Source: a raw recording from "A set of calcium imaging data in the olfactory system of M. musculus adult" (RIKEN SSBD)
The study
In vivo two-photon GCaMP imaging in adult mice, from sensory neurons and their axon terminals to mitral/tufted cells of the olfactory bulb. The collection was made to compare activity during different nasal airflows and during odors at several dilutions.

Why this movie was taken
It is one of many trials pairing benzaldehyde or valeraldehyde with periodic or continuous airflow. Here the labels indicate valeraldehyde 1:100 with continuous airflow instead of sniff pulses; the odor itself may be pulsed. The signal is thought to come from mitral/tufted cell dendrites in glomeruli (inferred); GCaMP variant not recorded. Both panels show the same 509 x 24 µm strip (0.66 µm per pixel). Top: gray fluorescence. Bottom: dF/F against the mean of 47-52 s, blurred: black no change, red +30%, yellow +80%, white +150% or more, blue -25%, cyan -50%. There are 207 frames, 0.106 s apart, each the mean of 3 scans, covering 47.0-68.8 s of a 76 s recording. Odor onset is not recorded; about 54 s is inferred from sampled trials of the series. Motion, bleaching and detector offset are uncorrected, so shifts or drift can mimic dF/F changes. The trial was not chosen for its content and may be uneventful.

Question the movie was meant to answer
Does calcium signal along the strip change around odor delivery under continuous airflow, and if so where, when and in which direction?

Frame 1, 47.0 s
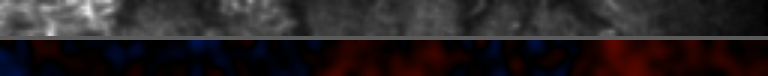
Mitral and tufted cells, the output neurons of the olfactory bulb, each send an apical dendrite into a single glomerulus, where it receives glutamate from sensory axons that all express the same odorant receptor. Depolarization and spikes let calcium into these dendrites and GCaMP brightens, while periglomerular and short-axon cells provide inhibition that can lower the signal. In other work, airflow alone, patterned or steady, drives sensory axons in about half of all glomeruli (reviewed in PMC13116878), because sensory neurons also respond to air pressure. Here steady airflow probably removes the sniff rhythm, so the trial asks which glomeruli valeraldehyde excites or suppresses without sniff pulses.

The strip probably crosses several glomeruli: patches of neuropil tens of micrometers wide, separated by darker gaps that may be periglomerular cell layers or vessels. The patch at one end and a smaller one nearby show bright, tangled processes, reflecting stronger GCaMP expression, better focus or higher resting calcium; the far end is dim.

The tissue is at pre-odor rest, about 7 s before the inferred onset. Most neuropil lies near its baseline, but the middle patches are about 3-5% above it and a region toward the dim end about 10%. That could be spontaneous activity, though small drift or noise yields similar values.

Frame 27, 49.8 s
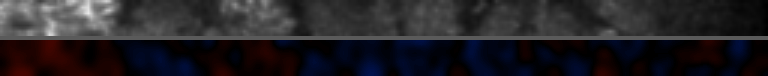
The mitral and tufted dendrites are still at rest, with small fluctuations in calcium signal and no lasting excitation or suppression. The elevation noted at 47.0 s in the middle and dim-end patches did not persist: both fell slightly below baseline by 48.0 s, and the dim-end patch then rose again and returned close to its mean.

Some of these fluctuations follow the patch borders. Two small neighbouring patches rose briefly near 49.3 s, and at 49.8 s the bright patch is weakly elevated up to its dark edge. Since dendrites in one glomerulus share sensory input and are electrically and synaptically coupled, they could brighten together during spontaneous activity, and residual airflow-driven input is possible. The processes hold their positions, so large motion is unlikely, but noise or slight focus drift could still produce changes this small. They set the floor that an odor response must exceed and outlast.

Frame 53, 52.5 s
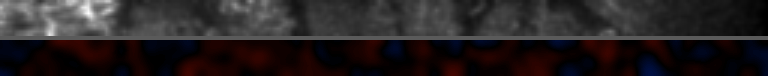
The mitral and tufted dendrites are still at rest, and no glomerulus shows a lasting change in calcium signal. The bright patch's weak elevation at 49.8 s faded within about a second, so it was not the start of a response.

Instead, most of the strip dipped slightly below its mean at 51.1 s. The middle patches alone then rose about 5% above it at 51.3 s and fell back by 51.5 s, and much of the strip from the bright patch through the middle ones lay weakly above its mean at 52.5 s. The brief middle rise respects the dark gaps on either side, as spontaneous input to particular glomeruli would, whereas the wider swing crosses them. Glomeruli tuned to different odorants would need a common drive for that, perhaps a shift in brain state, or slight focus or laser drift that dims and brightens everything together.

No regular beat has appeared in any patch, which suggests that steady airflow leaves little sniff-like rhythm in the resting input. In a trial of this series with periodic airflow, the same strip oscillates every 0.6 s before odor. The rise at 52.5 s is too small and brief to call an odor response.

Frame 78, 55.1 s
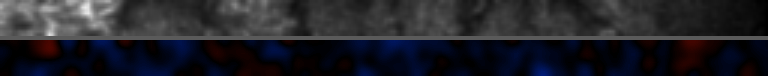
The mitral and tufted dendrites show no clear excitation by 55.1 s, about 1 s after the inferred odor onset. The most consistent change is a weak dip in the two adjoining middle patches. They fell below baseline at 52.9 s, largely recovered by 53.8 s, then dipped again across both at 54.3-54.7 s, stopping near the dark gaps on either side while the next patches toward the dim end rose briefly. By 55.1 s the dip is patchier and most of the strip sits slightly below its mean.

A drop that respects these borders is harder to explain by laser drift alone, and so gives local activity more weight than the strip-wide swing at 52.5 s did. Periglomerular or short-axon inhibition, or a lull in spontaneous sensory input, could lower dendritic calcium this way. But the first dip preceded the inferred onset, so odor-driven suppression is not established, and uneven focus drift remains possible. The dim-end patch's rise at 53.3 s also faded quickly.

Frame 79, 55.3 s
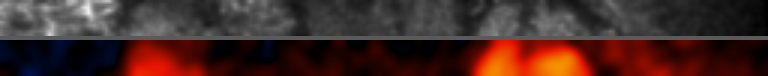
Valeraldehyde has probably reached the sensory neurons, and a few glomeruli are now strongly excited. Within about 0.1 s, mitral and tufted dendrites in two neighbouring patches toward the dim end went from slightly below baseline to roughly 45-55% above it. The patch beside the bright one rose by about 20-30%. These rises far exceed the earlier fluctuations, and the raw fluorescence brightens in the same places while the processes hold position, so focus or laser drift is an unlikely cause.

The selectivity suggests that sensory axons carrying valeraldehyde-sensitive receptors are releasing glutamate there, while the bright patch stays slightly below baseline and most middle neuropil rises only weakly. The two neighbouring peaks are separated by a weaker band over a dark gap, so they may be two glomeruli or lobes of one. Near-synchronous onset in separated patches fits odor arrival, about 1.3 s after the inferred onset; delivery delay could explain the lag. The bright patch's small dip does not establish inhibition.

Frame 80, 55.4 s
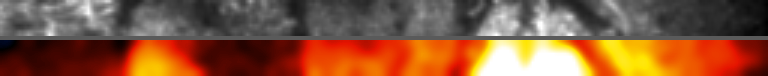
Valeraldehyde-evoked excitation has intensified and spread to more glomeruli within about 0.1 s. Mitral and tufted dendrites in the two leading patches jumped from about 45-55% to 150% or more above baseline, while the patch beside the bright one reached roughly 50-70%. The middle patches went from near baseline to about 30-60%, and neuropil just beyond the leading pair reached about 80%. Because the detector offset is not subtracted, dF/F in that dim neuropil is more likely understated than inflated.

Recruitment is graded: the middle rise begins sharply at a dark gap, and the neuropil between that gap and the early-responding patch stays weak, at about 10%. Raw brightening in fixed structures supports a real calcium increase, although light from the strongest patches may add to their neighbours. Sensory neurons with more sensitive receptors probably fire first as odor builds, and others follow, but GCaMP's lag could make weaker inputs merely appear later. The bright patch's earlier dip has given way to a rise of about 9%, so there is no sustained suppression there.

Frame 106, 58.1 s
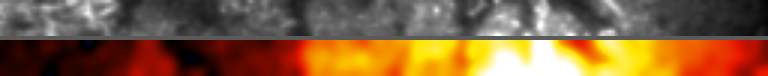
Valeraldehyde now drives the responsive glomeruli in a regular train of bursts, one every 0.6 s. Mitral and tufted dendrites in the middle patches peak at 55.6, 56.1, 56.7, 57.4 and 57.9 s, each time about 95-125% above baseline, and sink to about 30-50% between. The dim neuropil beyond the pair beats with them. The leading pair stays at 150% or more through the first trough, then dips to about 110-130% in the later ones. The patch beside the bright one peaks up to a frame before the middle and weakens from about 60% to 40% over the five bursts, perhaps through adaptation.

The strip showed no such beat before odor, so ordinary breathing is an unlikely source unless it shows only when odor is present. In periodic-airflow trials of this series an artificial sniff comes every 0.6 s, the same interval, so pulsed odor or gated airflow probably sets the rhythm.

Other neuropil responds only to the onset. The bright patch reaches about 30% at 55.7 s and is below 10% by 56.0 s; the weak neuropil beside it reaches nearly 60% at 55.6 s and then settles at about 10-25%. Rapid adaptation or recruited inhibition could cut both short. A small body about 10 µm across at the pair's far edge does the opposite, climbing from about 60% at the first burst to nearly 140% at the fifth, as if each burst arrived before calcium from the last had cleared.

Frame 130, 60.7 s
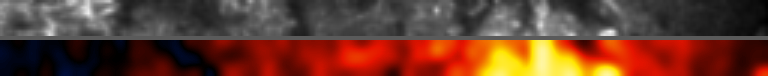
The train of bursts continues at the same 0.6 s beat, with four more at 58.5, 59.2, 59.7 and 60.3 s. Mitral and tufted dendrites in the middle patches return to about 100-120% above baseline each time and fall to about 25-40% between, so they show little adaptation. The leading pair reaches the display limit at each burst, but its troughs are deeper than before, at about 85-110%. It may stay high between bursts because its input is stronger, or because calcium and GCaMP decay too slowly to empty it in 0.6 s.

The patch beside the bright one swings between about 30-35% and near baseline, roughly half the size of its first burst. So output declines in this glomerulus while the middle ones hold. In other work, mitral/tufted output can adapt to repeated odor while sensory input stays fairly stable (PMC8474650), though peripheral adaptation is equally possible here. This patch also rises about 0.1 s before the middle in every cycle. Such glomerulus-specific latencies, repeated across inhalations, are present in the glutamate input itself (PMC8059884), so receptor and axon timing could set the lead.

The small body at the pair's edge has climbed to 150% or more at each peak. The bright patch takes no part and stays near its mean.

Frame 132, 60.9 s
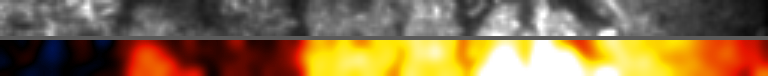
The tenth burst of the train is re-exciting the valeraldehyde-responsive glomeruli, again 0.6 s after the last. Mitral and tufted dendrites in the leading pair return to 150% or more above baseline within about 0.2 s. The patch beside the bright one goes from about 5% to roughly 30%, with most of its rise done by 60.8 s. The middle patches and the neuropil beyond the pair are then only partway up, and reach about 85-105% at 60.9 s.

This order repeats the first onset at 55.3-55.4 s and every burst since, with the patch beside the bright one ahead of the middle by about 0.1 s. Receptor sensitivity or circuit delay therefore sets the same sequence anew in each cycle, though frames 0.1 s apart resolve it only coarsely. The full recovery of the middle patches also shows that the preceding trough was the gap between bursts and not lasting adaptation or odor loss. A steep, shared rise fits a pulse of odor or airflow, but neither was recorded.

The bright patch and the weak neuropil barely join, so recruitment remains selective.

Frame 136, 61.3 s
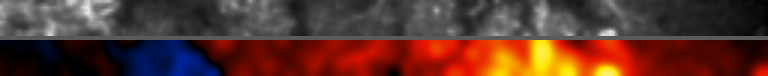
The tenth burst has ended, and the valeraldehyde-responsive glomeruli are rapidly losing their excitation. Mitral and tufted dendrites in the patch beside the bright one fade first, weakening by 61.0 s while the middle patches are just peaking at about 95-115% above baseline. The middle patches then drop to about 20-25% by 61.3 s, and the leading pair, at or near 150% until 61.1 s, falls to about 60-70%. The order resembles the onset, so this patch runs ahead through the whole cycle.

The pair takes about 0.3 s to lose half of its signal and the middle patches about 0.2 s. That slower decay would leave the pair high whenever the next burst came within 0.6 s, which supports the idea that calcium and GCaMP kinetics helped bridge the earlier gaps. Stronger input, by pushing GCaMP toward saturation, could itself slow the fall.

The patch beside the bright one also undershoots, reaching roughly 10% below baseline, while the bright patch stays near its mean. That local drop fits periglomerular or short-axon inhibition, or loss of spontaneous input, better than laser drift, but the undershoot is small and so far brief.

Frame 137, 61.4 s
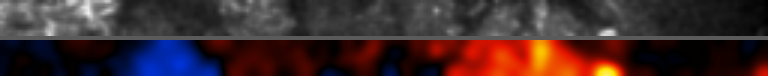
The responsive glomeruli keep losing excitation, and most of them are now back at rest. Mitral and tufted dendrites in the middle patches fall from about 20-25% to within roughly 10% of baseline, and the neuropil beyond the leading pair also returns to its mean. This trough is deeper than any between the bursts. At the 0.6 s beat the next rise should already have begun, first in the patch beside the bright one, yet that patch is still falling. Sensory input has probably stopped, perhaps because odor delivery has ended.

Only the leading pair stays clearly excited, at about 35-55%. A small bright body at its far edge, which had built up its signal over the train of bursts, remains near 90% while the neuropil around it empties. At about 10 µm across it may be a cell body or thick dendrite, where calcium typically clears more slowly than in fine processes.

The patch beside the bright one sinks further, to about 15-20% below baseline. With the bright patch nearly unchanged, that strengthens the case for local inhibition or lost spontaneous input, though focus drift is not excluded.

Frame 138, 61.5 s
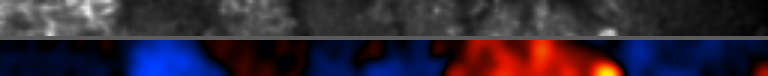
The excited glomeruli are now passing from recovery into undershoot. Mitral and tufted dendrites in the middle patches, back near rest at 61.4 s, slip to roughly 5% below baseline, and the neuropil beyond the leading pair falls to about 5-10% below it. No rise has come where the 0.6 s beat would place the next burst. The patch beside the bright one, which declined first, is lowest at about 20-25% below. The leading pair is still falling, to about 25-30% above baseline, while the small bright body at its far edge clears more slowly.

The weak neuropil between the early patch and the middle stays slightly above baseline, so uniform laser dimming does not explain the pattern. Undershoot is mostly in glomeruli that were just excited, suggesting that excitation recruits periglomerular inhibition or leaves the cells hyperpolarized; loss of spontaneous input would look similar. The new dips in the middle are one frame old and no larger than the pre-odor fluctuations.

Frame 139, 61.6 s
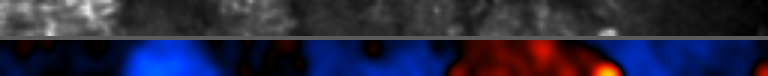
The leading pair of glomeruli is approaching rest, and the glomeruli that emptied before it stay in undershoot. Mitral and tufted dendrites in the pair drop from about 25-30% to 10-15% above baseline, having lost roughly a third to half of their signal in each of the last few frames. That steady decline is what calcium clearance and GCaMP unbinding would give if sensory input had nearly stopped. The small body at the pair's far edge still holds about 60%, in keeping with slower clearing in a thicker compartment.

The middle patches now lie about 10% below baseline, a second frame of decline, and the early patch remains lowest at about 25% below. The weak neuropil, which I used at 61.5 s to argue against uniform dimming, has also slipped to near its mean. The bright patch, however, stays within about 2% of baseline, so local inhibition or lost spontaneous input still fits better than a strip-wide drift.

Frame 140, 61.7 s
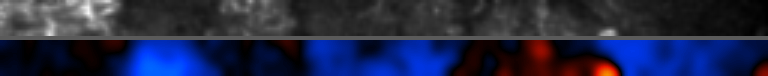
The undershoot is deepening in the middle glomeruli while the early one levels off, so each follows the same course at its own delay. Mitral and tufted dendrites in the middle patches sink from about 10% to about 15% below baseline, a third frame of decline that now reaches beyond the pre-odor dips. The patch beside the bright one holds at about 25% below, probably near its floor.

The leading pair is nearly at rest: both halves are within about 10% of baseline, and only the bright processes between them retain about 15%. The small body at its far edge still holds about 50%, again clearing more slowly.

Falling below baseline requires less calcium than at rest, so an end to odor input alone would not suffice; inhibition, after-hyperpolarization or lost spontaneous input must probably add to it. The bright patch and weak neuropil stay close to their means, which still argues against uniform dimming, though not against uneven focus drift.

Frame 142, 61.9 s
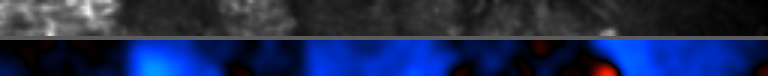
The responsive glomeruli have now all lost their excitation, but they are settling at different levels. Mitral and tufted dendrites in the leading pair are within about 10% of baseline, no longer clearly excited. The middle patches are about 15-20% below it, and a small area that had stayed near rest at 61.7 s has now dipped too, as expected if a whole glomerulus shares the change. The neuropil beyond the pair deepens to about 25% below, though its dim signal makes that value uncertain. The early patch stays lowest, at about 30% below.

The undershoot does not scale with the preceding excitation: the pair responded most and has not clearly undershot, while the early patch responded only moderately. This weakens after-hyperpolarization as the main cause and favours local inhibition or lost spontaneous input, unless the pair is simply later. The small body at the pair's far edge still holds about 30-40%, and the bright patch remains near its mean.

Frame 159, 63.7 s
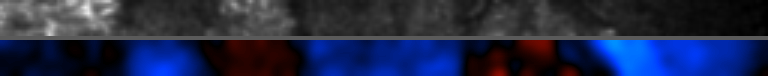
Odor-driven excitation has ended, leaving the responsive glomeruli in a prolonged low-calcium state. Bursts had come every 0.6 s, and none has followed the tenth at 60.9-61.0 s for nearly 3 s, so about four beats are missing and the odor pulses have most likely stopped. The small body at the leading pair's edge also clears to near baseline by 62.9 s.

Mitral and tufted dendrites in the middle patches bottom out about 20-25% below baseline near 62.6 s and ease to about 12-15% below; the dim neuropil beyond the pair stays about 20-33% below. The early patch slowly recovers from about 30% to 17% below. The bright patch keeps its mean, so bleaching is not the cause. In other work, suppressed mitral/tufted calcium is nearly always matched by a fall in glutamate input (PMC8059884), which favours reduced sensory or external tufted drive over inhibition acting directly on these dendrites, though neither is measured here. A second valeraldehyde trial under continuous airflow shows the same low patches, so chance focus drift is an unlikely explanation.

The leading pair undershoots too, later and less: about 10% below baseline at 62.3-62.8 s, then patchily 5-10% above at 63.7 s, too brief to call renewed excitation. The weak neuropil settles about 5% above baseline.

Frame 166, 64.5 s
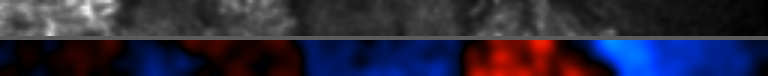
The leading pair is slowly regaining calcium while the other odor-responsive glomeruli stay low. Its mitral and tufted dendrites climb unevenly from about 5% above baseline to roughly 15-25%, easing back at 64.1-64.2 s before filling both halves by 64.5 s. I called this too brief at 63.7 s, but it has now lasted nearly a second. It is still far weaker than the earlier bursts, which rose within about 0.2 s and recruited the middle patches; those remain about 10% below baseline. So a new odor pulse is unlikely. Release from inhibition, returning spontaneous input or lingering odor at the most sensitive glomeruli could raise the pair alone.

The early patch keeps recovering, to about 5-10% below baseline, probably as inhibition fades or spontaneous input returns. The dim neuropil right beside the pair stays about 30% below, however. Such adjoining opposite offsets could come from a slight focus shift, but sideways movement is well under 1 µm, and the other continuous-airflow trials of this series also show the pair rising after odor.

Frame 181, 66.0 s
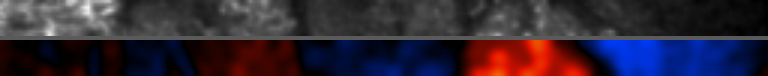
The leading pair of glomeruli has settled into a weak but lasting elevation instead of producing another burst. Its mitral and tufted dendrites step from about 15-25% to 20-30% above baseline by 64.8 s, then hold there to 66.0 s with only flicker. The level is highest, around 40%, along a few bright processes that keep their places. The earlier bursts came every 0.6 s and swung steeply, and no such beat is left here, so this plateau fits tonic drive better than renewed odor pulses: probably lingering odor at sensitive receptors, release from inhibition, or persistent firing of the local network.

The other responsive glomeruli do not join, but they are recovering. The middle patches and the early patch are both about 5% below baseline, the weak neuropil is 5-10% above, and the dim neuropil beside the pair has eased from about 30% to 20% below. The pair and the dim neuropil are therefore rising together. A growing focus shift should have pushed their opposite offsets further apart, so a slow return of activity explains them better, though a small fixed shift is not excluded.

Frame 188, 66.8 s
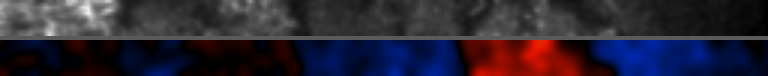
The leading pair of glomeruli keeps its weak plateau, and no new burst of input arrives. Its mitral and tufted dendrites hold about 20-35% above baseline to 66.5 s, then ease to roughly 15-25% by 66.8 s, still highest along the same bright processes.

Other patches waver slightly too. The bright patch rises briefly by about 6% near 66.3 s and is back at its mean by 66.6 s, the middle patches slip from about 5% to 10% below baseline by 66.7 s, and the weak neuropil loses most of its small elevation. Changes this small and brief resemble the pre-odor swings, so they may reflect common spontaneous drive, or slight dimming or focus change, rather than new inhibition.

The dim neuropil beside the pair goes the other way in the last frame, from about 20% to 15% below. The two opposite offsets shrinking together is what a small focus shift partly reversing would give, though one frame cannot separate that from returning activity.

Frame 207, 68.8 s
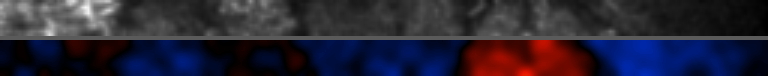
The glomeruli have settled into a slow post-odor state, with no new burst through the end of the movie, now nearly 8 s after the 60.9 s peak. Mitral and tufted dendrites in the leading pair keep their tonic elevation, at about 25% at 67.1 and 68.2 s, with nearly 40% along the same fixed processes at 68.2 s, easing to about 15-20% by 68.8 s.

The early patch nears baseline at about 67.6 s, then slips back to about 8% below. The middle patches hover about 5% below, so the sag at 66.8 s did not grow into new inhibition.

The dim neuropil beside the pair is about 18% below at 67.1-67.6 s and about 14% below at the end, less than half its deepest undershoot, while the pair stays elevated. The two opposite offsets therefore do not track each other closely, which weakens the 66.8 s argument for a focus shift. The bright patch ends at its baseline mean, so bleaching is negligible there. The clear answer is a selective train of ten bursts, 0.6 s apart, from 55.3 to about 61.5 s; the slowly fading undershoot and the weak plateau are smaller but outlast it.

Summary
Mitral and tufted cells receive glutamate from sensory axons in glomeruli, each fed by one receptor type, while local interneurons inhibit them. Their dendritic calcium, reported by GCaMP, fluctuated only weakly and without a regular beat from 47.0 to 55.1 s. At 55.3 s two neighbouring patches (the leading pair) and the patch beside the bright one (the early patch) brightened abruptly. By 55.4 s the pair reached 150% or more above baseline and the middle patches about 30-60%. The bright patch and the weak neuropil joined only the onset, peaking near 30% and 60% at 55.6-55.7 s; the weak neuropil kept 10-25%. Valeraldehyde probably drove this selective input.

Excitation then came as ten bursts 0.6 s apart, the last at 60.9-61.0 s. The middle patches returned to about 95-125% at each burst, the early patch fell from about 60% to 30%, and a small body about 10 µm across built up its signal from burst to burst. Excitation collapsed by about 61.5 s in most patches and by 61.9 s in the pair. The early patch, middle patches and dim neuropil beyond the pair fell about 20-33% below baseline and recovered gradually, to about 5-15% below at 68.8 s. The pair dipped about 10% below at 62.3-62.8 s, then held a weak plateau of about 15-30% from 64.5 s to the end. Reduced excitatory drive or inhibition could explain the low state.

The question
Yes for the change itself, only partly for its cause. Calcium signal clearly rises around the inferred odor delivery, starting at 55.3 s, about 1.3 s after the inferred onset. The rise is strongest in the leading pair, graded in the middle and early patches, and transient in the bright patch. It far exceeds the fluctuations at 47.0 s, and raw fluorescence brightens in the same structures. Signal then drops below baseline in several responsive patches (61.4 and 61.9 s) and is still slightly low at 68.8 s. Sideways shift stays under about 0.3 µm and the bright patch ends at its baseline, so motion and bleaching contribute little; a small focus change is not excluded. A second valeraldehyde trial under continuous airflow repeats the ten bursts and the low state. A periodic-airflow trial shows one thing that continuous airflow removed: there the same strip oscillates every 0.6 s before odor, by up to about 20% in the middle patches, against 1-2% at most here. Without recorded odor timing or a blank trial, the movie cannot prove that odor caused the changes.

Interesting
1. Excitation was strictly rhythmic during the odor although airflow was nominally continuous, and no such beat existed before or after. The 0.6 s interval equals the artificial sniff interval of the periodic trials, so pulsed odor or gated airflow is likelier than free breathing. I am confident of the rhythm, less so of its source; recording respiration, flow and odor concentration, with air-only trials, would settle it.

2. The early patch rose with the first responders at 55.3 s, led the middle by about 0.1 s in every cycle, lost half its amplitude over the train, and was about 15-20% below baseline at 61.4 s while the pair was still excited. Receptor kinetics could set this timing, since glomerulus-specific latencies are already present in the glutamate input in other work (PMC8059884); faster local inhibition is the alternative. I am fairly confident of the lead but not its cause; faster imaging of sensory terminals and dendrites, with inhibition blocked, would test it.

3. After the odor response, the pair kept a plateau while its neighbours were low. The other continuous-airflow trials also show a raised pair after odor, more strongly with benzaldehyde, so a chance focus shift is unlikely. Lingering odor, network firing or release from inhibition could explain it. Confidence is moderate that it is real and low on its cause; a calcium-insensitive reference, motion-corrected volumes and blank trials would help.

